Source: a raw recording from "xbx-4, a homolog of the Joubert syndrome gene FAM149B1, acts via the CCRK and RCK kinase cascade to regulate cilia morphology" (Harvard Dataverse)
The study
The authors study XBX-4, the worm homolog of the Joubert syndrome protein FAM149B1, in sensory cilia. They film GFP-tagged XBX-4 in live wild-type worms and dyf-18 mutants (DYF-18 is the worm's CCRK kinase), in amphid and AWA cilia (head) and phasmid cilia (tail).

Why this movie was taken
It is one of many recordings collected to make kymographs and measure particle velocities. The deposit also includes recordings filed as not moving or discarded; which group this one belongs to is not stated, so movement should not be assumed. It shows the tail of a dyf-18 mutant. Grey is XBX-4::GFP, expressed from the xbx-4 promoter (promoter and tag order inferred from the file name); dendrites and tissue autofluorescence may also appear. Single focal plane, one channel (488 nm), 218 frames about 0.301 s apart, 0 to 65.3 s; 512 x 512 px, 0.133 µm per pixel (field about 68 µm). No stimulus is recorded; age, immobilisation and orientation are unknown. Smoothing and fixed contrast (gamma 0.5) were applied, so the brightest spots may clip. There was no bleach correction, and no drift or focus correction was applied for this version.

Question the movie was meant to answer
Where is XBX-4::GFP in the phasmid cilia of a dyf-18 mutant, and does any of the signal move along them, and if so how fast?

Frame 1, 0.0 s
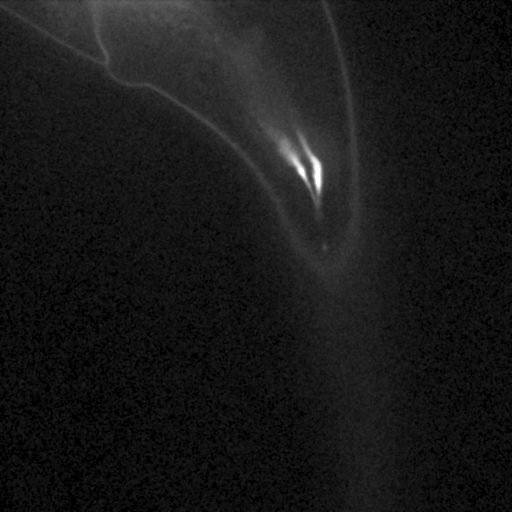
The tail holds the phasmid sense organs, left and right, each with two chemosensory neurons, PHA and PHB. Their dendrites run posteriorly from cell bodies in the lumbar ganglia, and each ends in a cilium that reaches the outside through a channel made by sheath and socket glia. In wild-type cilia, intraflagellar transport (IFT) supplies the axoneme: kinesin-II and OSM-3 carry trains outward at about 0.7 µm/s along the middle segment, OSM-3 alone continues faster distally, and dynein returns them. The kinase DYF-18 helps regulate cilium length and IFT, so the recording asks where XBX-4 sits without it, and whether it travels.

XBX-4::GFP is concentrated in two neighbouring processes, probably one PHA/PHB pair, which converge toward the tail tip posterior to the probable anal notch. Each process has a dimmer anterior stretch, likely distal dendrite, leading into a strongly enriched stretch several micrometres long, then a fainter posterior end. XBX-4 therefore appears to reach the ciliary region without DYF-18, although no base marker fixes the dendrite–cilium boundary. The thicker, brighter process may hold more protein or simply lie in better focus, and its core may clip, hiding particles. One frame cannot show transport; the diffuse anterior glow may be autofluorescence or out-of-focus neuronal signal.

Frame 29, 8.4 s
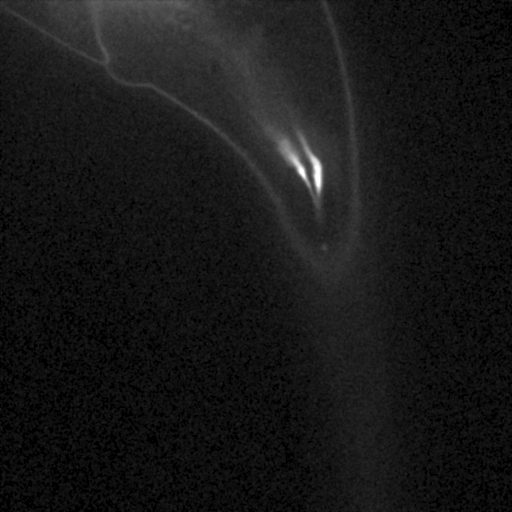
XBX-4 keeps the same distribution over these 8.4 s: both processes still hold their enriched stretch, with dimmer protein anterior to it and a faint posterior taper where they converge. The cilia do not visibly lengthen, shorten or bend, and the tail stays still, so real displacement along a cilium would not be masked by body movement.

At the typical wild-type middle-segment rate of about 0.7 µm/s, an IFT train would cover roughly 6 µm in this time, about the length of the thicker bright stretch. The persistent enrichment therefore suggests either a retained, perhaps tethered, pool or a steady state in which arrivals balance departures. No discrete particle can be followed, but these views are more than a second apart and the saturated core could conceal small trains, so transport is not ruled out. The slight dimming is more probably bleaching or a small focus change than XBX-4 leaving.

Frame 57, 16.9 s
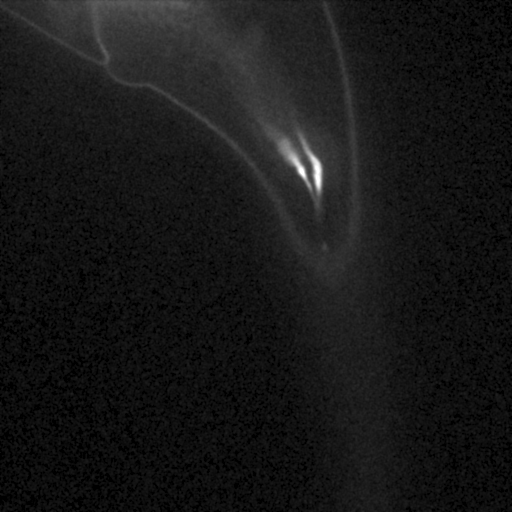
XBX-4 keeps its main pattern, but a small local excess now appears in the thinner process. From about 11 s a faint patch, roughly a tenth brighter than the protein around it, emerges just beyond the enriched stretch, and by 16.9 s it sits in the narrow posterior part. The neighbouring cilium shows nothing similar at the same level, and both cilia and tail stay still, so body movement or a shared focus change does not readily explain it. It is probably a small pool of XBX-4 leaving the enriched stretch toward the tip.

The bulk does not redistribute. Since the start, a train at the typical wild-type middle-segment rate could have covered about 12 µm, roughly twice the thicker bright stretch, yet both enriched stretches keep their position and length and no large front has spread posteriorly. No XBX-4 has obviously piled up in the taper, although that region may not be in full focus, and balanced two-way traffic would look the same.

The thicker process's core now looks slightly uneven, probably because modest dimming brings it nearer the display limit. The broad, soft anterior part of the thinner process may be a dendritic ending or periciliary region, or simply out of focus.

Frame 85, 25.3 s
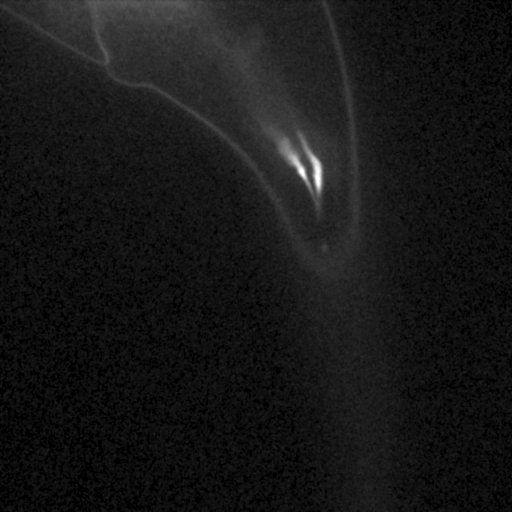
A small excess of XBX-4 travels slowly toward the tip along the thinner cilium. The patch that lay just beyond the enriched stretch at 16.9 s has moved about 0.9 µm posteriorly along the narrow stretch, at roughly 0.1 µm/s. It stays about a tenth brighter than its surroundings, and the level falls again behind it. The thicker cilium beside it shows no such moving patch, and the cilia and tail do not shift, so neither drift nor a common focus change fits well.

This is about seven times slower than a typical wild-type middle-segment train. In phasmid cilia, single kinesin-II motors move at about 0.1–0.35 µm/s while crossing the transition zone (PMC11043347), so a hindered or pausing train is possible. Loosely bound protein spreading with a tipward bias, or a local bulge passing along the cilium, could look similar.

Most XBX-4 is not visibly redistributed: both enriched stretches keep their positions while the whole signal dims slowly, probably by bleaching. The pattern still cannot separate a retained bulk pool from one refilled as fast as it empties.

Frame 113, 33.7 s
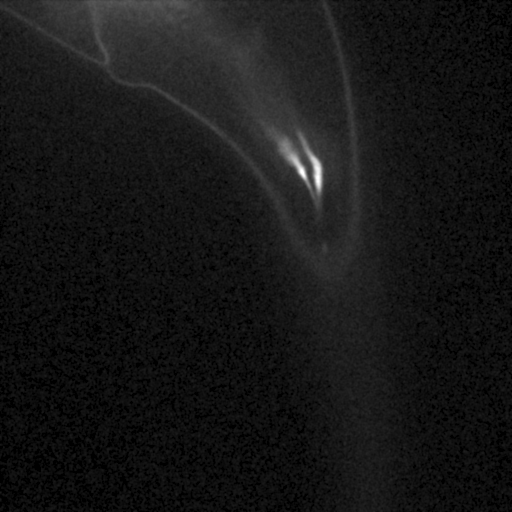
The slow patch of XBX-4 continues toward the tip of the thinner cilium and reaches the point where the two processes converge. It covers about another 0.8 µm, still near 0.1 µm/s, and fades into the shared posterior taper at about 31–34 s, leaving the narrow stretch behind it relatively dim. The bulk of XBX-4 stays in the enriched stretches, the bends are unchanged, and the taper does not visibly brighten or extend. One small delivery therefore produces no measurable build-up distally.

In mammals, FAM149B1 has been linked to the CCRK kinase pathway, and in other worm sensory neurons XBX-4 is placed upstream of DYF-18 (PMC9391949), so XBX-4 need not depend on the kinase for its placement. The enrichment here fits that order. If this allele removes kinase function, which is not stated, DYF-18 is not strictly required for XBX-4 to reach the ciliary region, although its amount or extent could still be altered.

No faster train at the typical wild-type rate stands out in the narrow stretch. Photobleaching part of a cilium and watching recovery would test how freely the retained protein exchanges.

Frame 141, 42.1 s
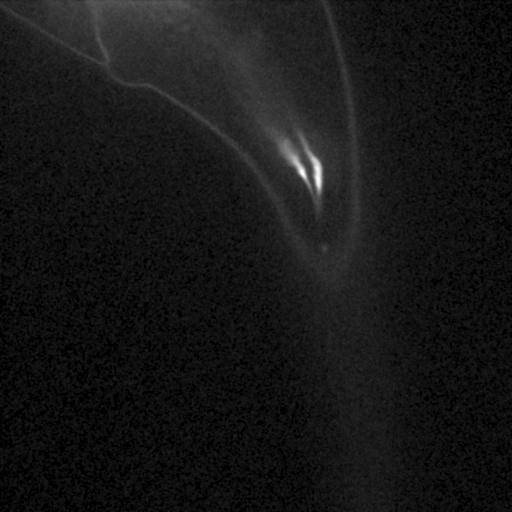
XBX-4 keeps its bulk distribution for another 8.4 s, and the thinner cilium's narrow stretch empties behind the patch that has just passed through it. The part nearest the convergence is about 15% dimmer than while the patch was crossing it, whereas the taper beyond has lost only about 5%, close to the general bleaching. The loss is therefore local, which fits departure of that small XBX-4 pool better than a focus change. The cilia and tail still do not move.

The shared taper shows no matching gain. The patch may be too small to register there once it merges with the signal from both cilia, or its XBX-4 may have dispersed, so where it ended up is unknown. Both processes otherwise retain their enriched stretches, bends and dimmer anterior parts. A pattern this steady does not show that individual XBX-4 molecules are immobile, since protein can evidently pass along a cilium while the overall profile hardly changes.

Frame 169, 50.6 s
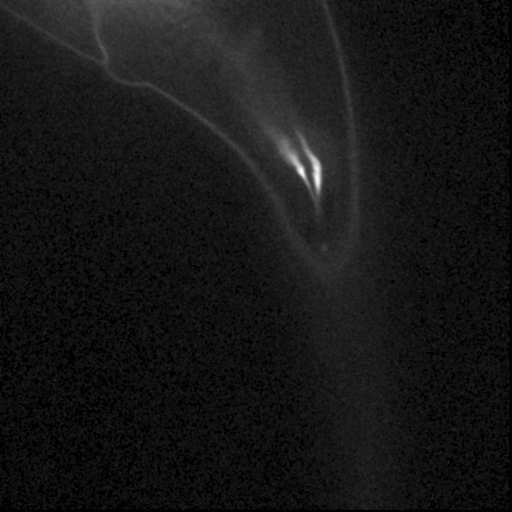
XBX-4 keeps its overall distribution until about 50.3 s: both processes retain their enriched stretches, bends and dimmer anterior parts, with no new build-up toward the tips. The thinner cilium's narrow stretch stays as faint near the convergence as it was at 42.1 s, apart from slow dimming, so it is not being refilled. No second patch like the earlier one can be followed along it.

The worm then probably twitches. Within the last 0.3 s both processes and the cuticle near the anus shift together toward the ventral side by about 0.1–0.2 µm, and the narrow stretch becomes slightly easier to follow into the shared taper while its more anterior part dims. A train at the typical wild-type middle-segment rate would cover only about 0.2 µm in that time, so XBX-4 transport could not have refilled it. A small change in tail position or depth is the likelier cause, and the cilium has neither shortened nor regrown. From here, any sub-micrometre step needs checking against whole-tail movement before being read as transport.

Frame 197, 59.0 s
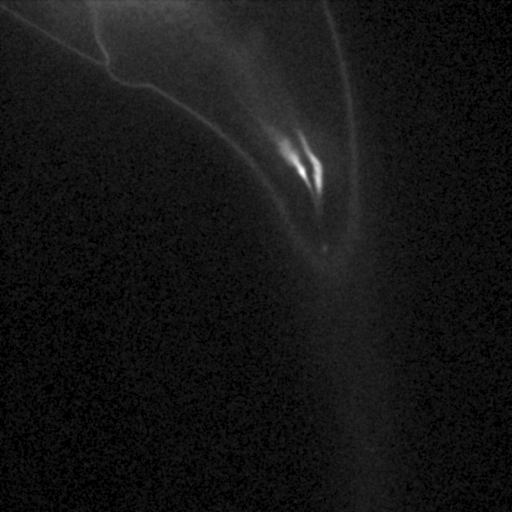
XBX-4 remains in the same parts of both processes, but the tail keeps shifting in small steps and alternately favours different parts of the two neurons. Between about 53.6 and 57.5 s the thinner process's bright stretch and the anterior parts of both processes dim by roughly a fifth to a quarter, while the thicker bright stretch and the region near the convergence become clearer. From 57.8 s this reverses within two seconds. By 59.0 s the thinner bright stretch is stronger than at the start, the thicker one is about a fifth weaker and slightly uneven, and the convergence has faded again.

PHA and PHB are separate neurons, so XBX-4 cannot simply pass from one cilium to the other. The changes are step-like, both processes move back together by about 0.1 µm at 57.8 s, and a small speck near the tail tip dims and recovers in time with the thinner process. Repeated small twitches that move the cilia through the focal plane fit better than transport. The thicker process's earlier brightness therefore cannot be taken as evidence that it holds more XBX-4. Neither cilium shows a change that can be separated from these shifts and read as a moving particle.

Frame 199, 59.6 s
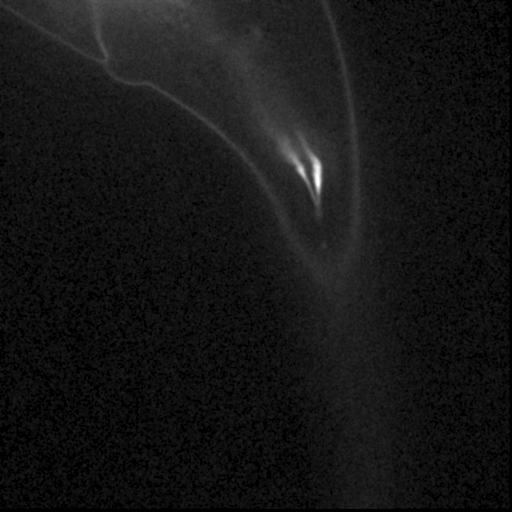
XBX-4 has not moved along the cilia here; the tail itself has shifted, bringing different parts of the two neurons into focus. Almost all of the change falls in the last 0.3 s: the thicker process's bright stretch regains its lead, the anterior parts of both processes fade, and the thinner process's narrow posterior stretch becomes traceable to the convergence again. A train at the typical wild-type middle-segment rate would cover only about 0.2 µm in that time, so IFT could not have refilled a stretch of about 3 µm.

Both processes and the cuticle near the anus shift together toward the ventral side by about 0.1 µm. Meanwhile the ventral and dorsal outlines of the tail move apart by a few tenths of a micrometre, as they would if a different depth of the body came into focus. The worm has probably twitched, with a change in depth that now favours the posterior parts. The rapid reversal strengthens the focus explanation for the 59.0 s imbalance. Because this sideways shift is about half of what a train would travel in one frame, kymographs across it would need alignment, and slower movement of XBX-4 cannot be judged here.

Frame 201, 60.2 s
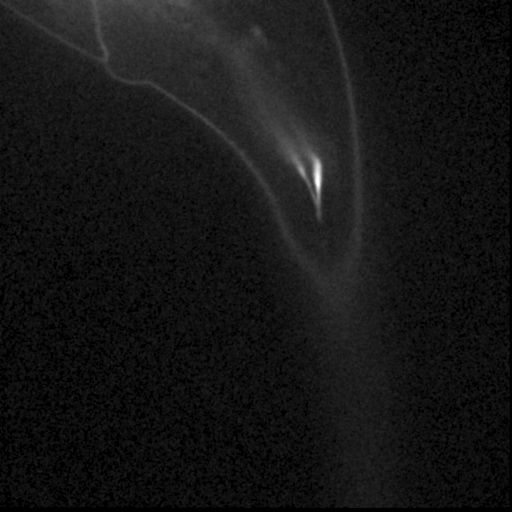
XBX-4 seems to shift tipward in both neurons, but the plane of focus is probably sliding along cilia that run obliquely in depth. Over 0.6 s the anterior parts of both processes fade and blur, and the thinner process's enriched stretch dims. Meanwhile the shared posterior taper becomes brighter and better defined over roughly 2–3 µm. A train at the typical wild-type middle-segment rate would cover only about 0.4 µm, and even one at the faster distal rate would cover less than 1 µm. The two cilia also change together, while a small body in the anterior tissue sharpens and a faint speck near the tail tip disappears, continuing the change in depth seen at 59.6 s.

The taper, probably the distal ciliary region, therefore holds more XBX-4 than its earlier faintness suggested, because focus partly set that brightness. No particle can be tracked through so large a change in depth, so transport cannot be judged in this interval.

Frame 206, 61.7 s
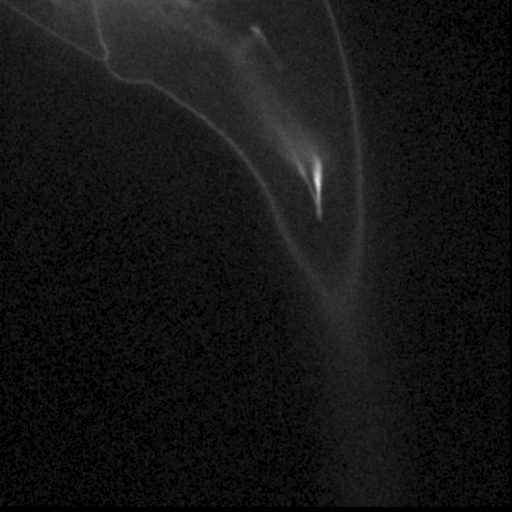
The tail is still drifting through the focal plane, so more distal parts of the cilia are now in focus while XBX-4 itself probably stays where it was. The dimming is gradual over 1.5 s: the anterior half of the thicker process and the enriched stretch of the thinner one fade, and the distal dendrites blur into a broad haze. The posterior taper stays clear and ends at the same point, so neither cilium has lengthened.

Away from the cilia, a thin process about 6 µm long emerges behind the small anterior body. Growth at roughly 4 µm/s would be implausibly fast for a neurite, so it was probably already there at another depth. It could belong to another neuron, perhaps of the opposite phasmid, or be autofluorescent.

As the thicker cilium dims, its peak looks less saturated and lies toward its posterior half. That peak makes no clear tipward step, and with the depth changing it cannot be read as an IFT train or as the true XBX-4 maximum.

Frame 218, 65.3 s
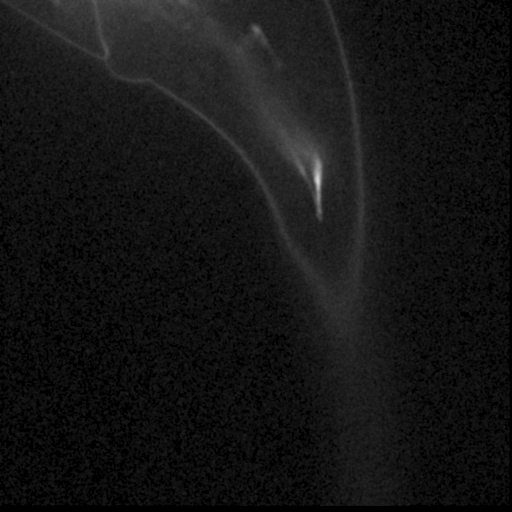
XBX-4 stays in the same parts of both phasmid processes as the tail settles at its new depth. The thicker process's brightest region dims slightly but does not advance over 3.6 s, when a train at the typical wild-type middle-segment rate would cover about 2.5 µm. The peak noted at 61.7 s therefore does not behave like a single moving train. The posterior taper keeps its end point, while the thinner process's narrow stretch fades again near the convergence, probably through residual depth change and bleaching.

The thin process behind the small anterior body remains without extending further, which supports a structure brought into focus rather than growth.

Over the recording, most XBX-4 remains enriched in the probable ciliary regions of this dyf-18 mutant. The one movement that could be followed is the faint patch in the thinner cilium, which travelled about 2 µm tipward at roughly 0.1 µm/s between about 11 and 34 s, while the tail was still. No train at wild-type IFT speed stood out, but small trains or balanced exchange could be hidden in the bright stretches. The focus-stable period before about 50 s is the part to trust for transport.

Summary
PHA and PHB sense the surroundings through cilia at the ends of their dendrites. In wild-type worms, motor-driven IFT trains supply and maintain these cilia, and the kinase DYF-18 helps regulate them. In this dyf-18 mutant, XBX-4 is concentrated in two converging processes, probably one PHA/PHB pair. Each has a dim anterior part, a strongly enriched stretch and a fainter posterior end. This bulk pattern persists from 0 to about 50 s while the signal slowly dims, probably by bleaching, with no visible drainage into the dendrites or build-up at the tips. Within it, one faint patch of XBX-4 moves slowly tipward along the thinner process between about 11 and 34 s, and the narrow stretch is dimmer after it has passed.

From 50.6 s the tail shifts in small steps, with reversible changes in focus at about 53.6–57.5 s and 57.8–59.3 s and a large change in depth from 59.6 s. By 65.3 s the anterior parts are blurred and the posterior taper is clear. Both processes and the surrounding tissue change together, too fast for IFT, so this later tipward shift is probably focus. No real lengthening of the cilia is visible.

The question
XBX-4 is in the probable ciliary regions, strongest along a several-micrometre stretch of each process (0.0, 25.3 and 50.3 s). It extends into a posterior taper best seen at 65.3 s. Without base or axoneme markers, the exact ciliary compartment is uncertain.

Most of the signal does not visibly move. One patch, about a tenth brighter than its surroundings, travels roughly 2 µm tipward in the thinner process at about 0.1 µm/s, some seven times slower than a typical wild-type middle-segment train. It is a single faint event in one cilium. No train at wild-type speed stands out in that process's narrow stretch before 50 s, where one adding about a tenth to the local signal should have been detectable. Weaker trains, traffic inside the clipped bright stretches and balanced exchange could still be hidden. The changes after 50.6 s should not be read as transport.

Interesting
1. The slow tipward patch stays within one cilium while its neighbour and the cuticle hold still, so drift or focus is an unlikely cause. It could be a hindered train, biased spreading of loosely bound XBX-4 or a passing bulge; single kinesin-II motors cross the phasmid transition zone at about 0.1–0.35 µm/s (PMC11043347). One wild-type recording of the same set (229) also shows weak tipward drift near 0.1 µm/s, while two other dyf-18 recordings (178, 179) show no clear equivalent, so its link to DYF-18 is open. Confidence is moderate to high that the signal moves, low on its cause. Co-image an IFT protein, and count such events in many cilia of both genotypes.

2. XBX-4 is graded along the thicker process, with a strong middle and weaker taper. The enriched stretch looks about 0.8 µm wide, and at 65.3 s its anterior part still looks wider (about 0.9 µm) than its taper (about 0.6 µm). It may be a periciliary region, a swelling, overlapping processes or a ciliary subdomain that favours XBX-4, although blur and early clipping exaggerate width. Confidence is moderate for the gradient, low for its cause. Co-image transition-zone, axoneme and membrane markers in wild type and dyf-18, using unsaturated z-stacks.

3. A small body with a thin process, about 20 µm anterior to the cilia, comes into focus by 65.3 s. It could be another ciliated neuron, perhaps PQR, or autofluorescence. Confidence is high that focus reveals it, low on identity. Co-label PQR with a neuron-specific marker and image non-GFP worms.

